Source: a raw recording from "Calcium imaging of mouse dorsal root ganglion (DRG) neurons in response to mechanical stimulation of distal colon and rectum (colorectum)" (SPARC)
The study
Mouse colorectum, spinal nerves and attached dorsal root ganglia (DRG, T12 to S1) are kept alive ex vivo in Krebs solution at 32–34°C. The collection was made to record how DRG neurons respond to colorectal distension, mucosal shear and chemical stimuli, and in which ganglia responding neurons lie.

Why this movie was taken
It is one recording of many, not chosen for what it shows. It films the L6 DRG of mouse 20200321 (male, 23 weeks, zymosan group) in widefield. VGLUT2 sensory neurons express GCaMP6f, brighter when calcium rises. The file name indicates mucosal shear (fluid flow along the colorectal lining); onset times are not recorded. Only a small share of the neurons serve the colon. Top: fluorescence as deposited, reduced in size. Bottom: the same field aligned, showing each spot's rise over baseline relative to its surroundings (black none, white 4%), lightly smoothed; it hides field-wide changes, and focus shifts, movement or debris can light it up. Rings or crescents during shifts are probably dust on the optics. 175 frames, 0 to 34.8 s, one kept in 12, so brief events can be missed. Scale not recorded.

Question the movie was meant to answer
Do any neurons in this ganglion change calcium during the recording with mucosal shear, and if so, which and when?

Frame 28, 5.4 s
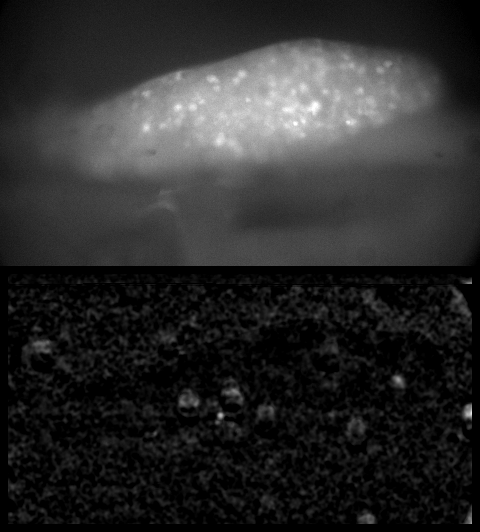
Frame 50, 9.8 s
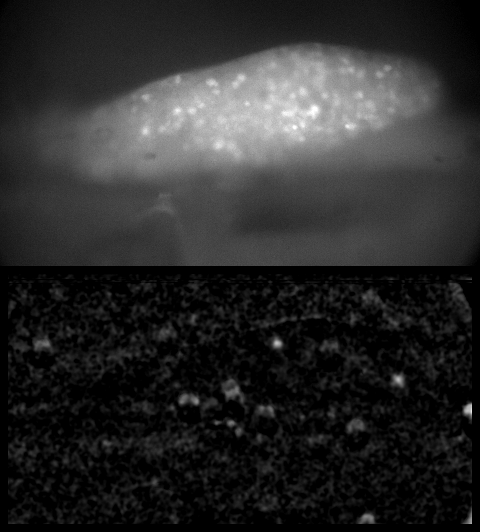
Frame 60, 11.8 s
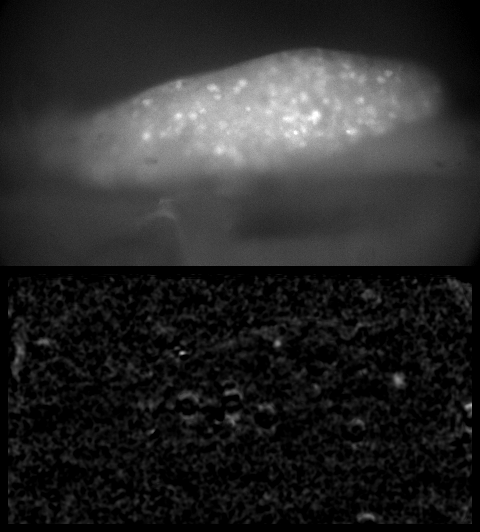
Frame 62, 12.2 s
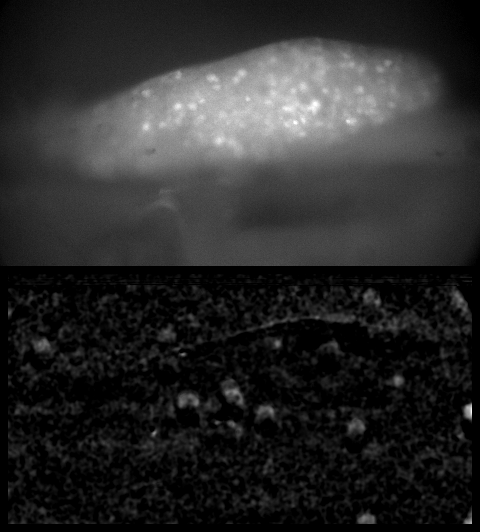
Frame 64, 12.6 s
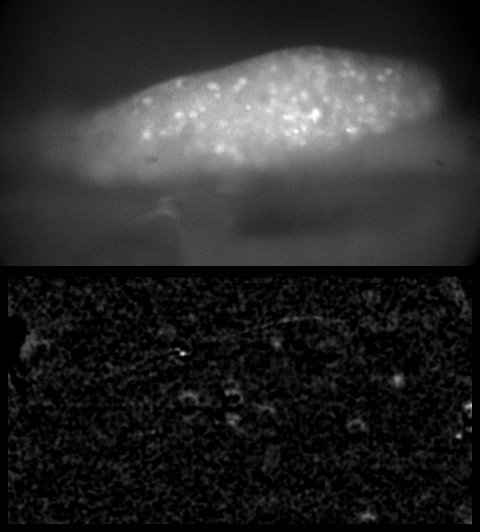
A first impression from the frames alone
A silent sensory neuron switches on about 0.6 s after the first displacement and holds a plateau for about 5 s. Seen: the soma shows no rise before 5.6 s, rises from 5.8 s, is on a plateau by 6.2 s and holds it to about 10.8 s while the tissue swings. It stays compact and fixed in the tissue. Established: GCaMP6f usually decays within a second or so of a brief burst, so a plateau implies continued spiking. Inference: this is the best candidate for a colorectal afferent driven by the probable flow. A soma at the same place rises at distension steps in two other recordings of this ganglion, so it may sense both shear and stretch, or only the stretch that flow causes.

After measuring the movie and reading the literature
A gut-nerve cell responds to flow and stretch
In one recording, one nerve cell in a mouse ganglion brightened about half a second after the tissue first moved during probable fluid flow through the attached gut, stayed bright for about five seconds and faded; the same spot also brightened in all three gut-stretching recordings checked but not in the only other flow recording checked.

First, what counts against the strong version. The response appears in 1 of 2 shear recordings of this ganglion, and nothing here separates shear from the stretch that flow may cause: there are no valve times, pressures or tracing.

What is seen is solid. The ganglion hangs on its nerve, and is tugged from 5.2 s. One soma near the upper margin, not visibly brighter than its surroundings beforehand, is flat until frame 29, rises at 5.8 s, reaches about 5% at 6.2 s and holds 4.3-4.8% to about 10.8 s before fading. The first reader's description is right. The spot stays within about 0.6 px of one place in the tissue while the tissue swings over 9 px. None of 773 other sites matches its onset step or its displacement-matched excess, although one matches its plateau level, a reminder that motion alone can be bright. It is present in the raw panel; smoothing and frame-skipping could hide spikes but not invent this.

The same spot, to within 0.8 px, also brightens at the first step of 3 of 3 distension recordings. Over all 12 steps, 6 exceed every null site, 3 are weaker and 3 are absent. In the two Lyr1 runs it stands above baseline at all four steps, the authors' criterion for a low-threshold muscular cell or, with shear, a muscular-mucosal cell. The absent responses are all in the blurrier Lyr2 recordings, yet the cell was visible at the first step of one of them, so focus is only a partial excuse.

Inference: a colorectal afferent of a known class, about 87% likely. I slightly favour stretch or pressure as the drive during flow, because the plateau resembles the cell's distension response and the authors describe shear spikes as usually below 2 Hz and singly resolved. A 5 s plateau probably means repeated spikes, but decay rates cannot show whether firing tapered: they overlap those after distension steps.

Two cautions. A second soma begins to rise before any displacement, so the 0.6 s delay is measured from an uncertain marker. And a short bump at 21.6 s, during a larger shift, is distinct from its neighbouring frames but not against every baseline.

The nearest paper opened, PMC6513768, classified 791 such afferents, with 18.4% of L6 cells muscular-mucosal. What is left as new is one more example, in a zymosan-group mouse.

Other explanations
1) Motion, focus or dust (about 4%). FOR: local sharpness falls during swings and 1 of 773 sites matches the plateau level. AGAINST: step and displacement-matched nulls (0 of 773 reach A), tissue-fixed peak, three-frame lag, and responses in distension movies with little residual motion.
2) Spontaneous burst coinciding with flow (about 6%). FOR: no timestamps, B rises before motion, second shear run negative. AGAINST: no pre-stimulus event in 5 movies; first-step response in 3 of 3 distension movies.
3) Traction on nerve or ganglion (about 6%). FOR: the ganglion is visibly pulled. AGAINST: the largest sustained shift gives only a brief bump; the signal falls while displacement holds.
4) Different cells at one place (about 3%). AGAINST: centroids within 0.8 px, though depth is unresolved in widefield.

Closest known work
PMC6513768 (opened) is the nearest: same kind of preparation, indicator and stimuli; 791 afferents, 90.8% in L6, of which 18.4% muscular-mucosal and 34% LT-muscular; Figure 3B-C captions give distension and shear responses. Differs: no zymosan in the passages read, nothing there on pressure during flow. Left as new: only one more example, in a zymosan-group mouse. PMC7991386 (opened): same classes in 456 afferents; shear spikes usually below 2 Hz, unlike this plateau. PMC6288476 (opened at passages): muscular/mucosal afferents respond to stretch and light mucosal distortion, pelvic only, ~25% of mechanosensitive pelvic afferents. PMC3791392 (opening seen in search; not opened): imaging of stretch-activated endings.

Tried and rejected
Motion, focus and dust: rejected by the step and displacement-matched nulls and peak tracking. Reading other movies at uncorrected coordinates understated the response; replaced by registered positions. Tapering of firing inferred from slow decay: withdrawn, decay constants overlap. The 21.6 s bump as a definite second response: downgraded, it depends on the comparison frames. Processing: the finding is in the raw top panel, not made by the smoothed display panel; spatial reduction mixes light from neighbours and lowers amplitude, and keeping one frame in 12 can hide single spikes and limits onset to 0.2 s, but neither would create a 5 s tissue-fixed plateau. The other movies show a black upper border that moves with the stimulus, so they were probably already stabilised when deposited. Full-rate timing, tracing and pressure: cannot be tested. Other mice not opened, because the soma cannot be followed there.

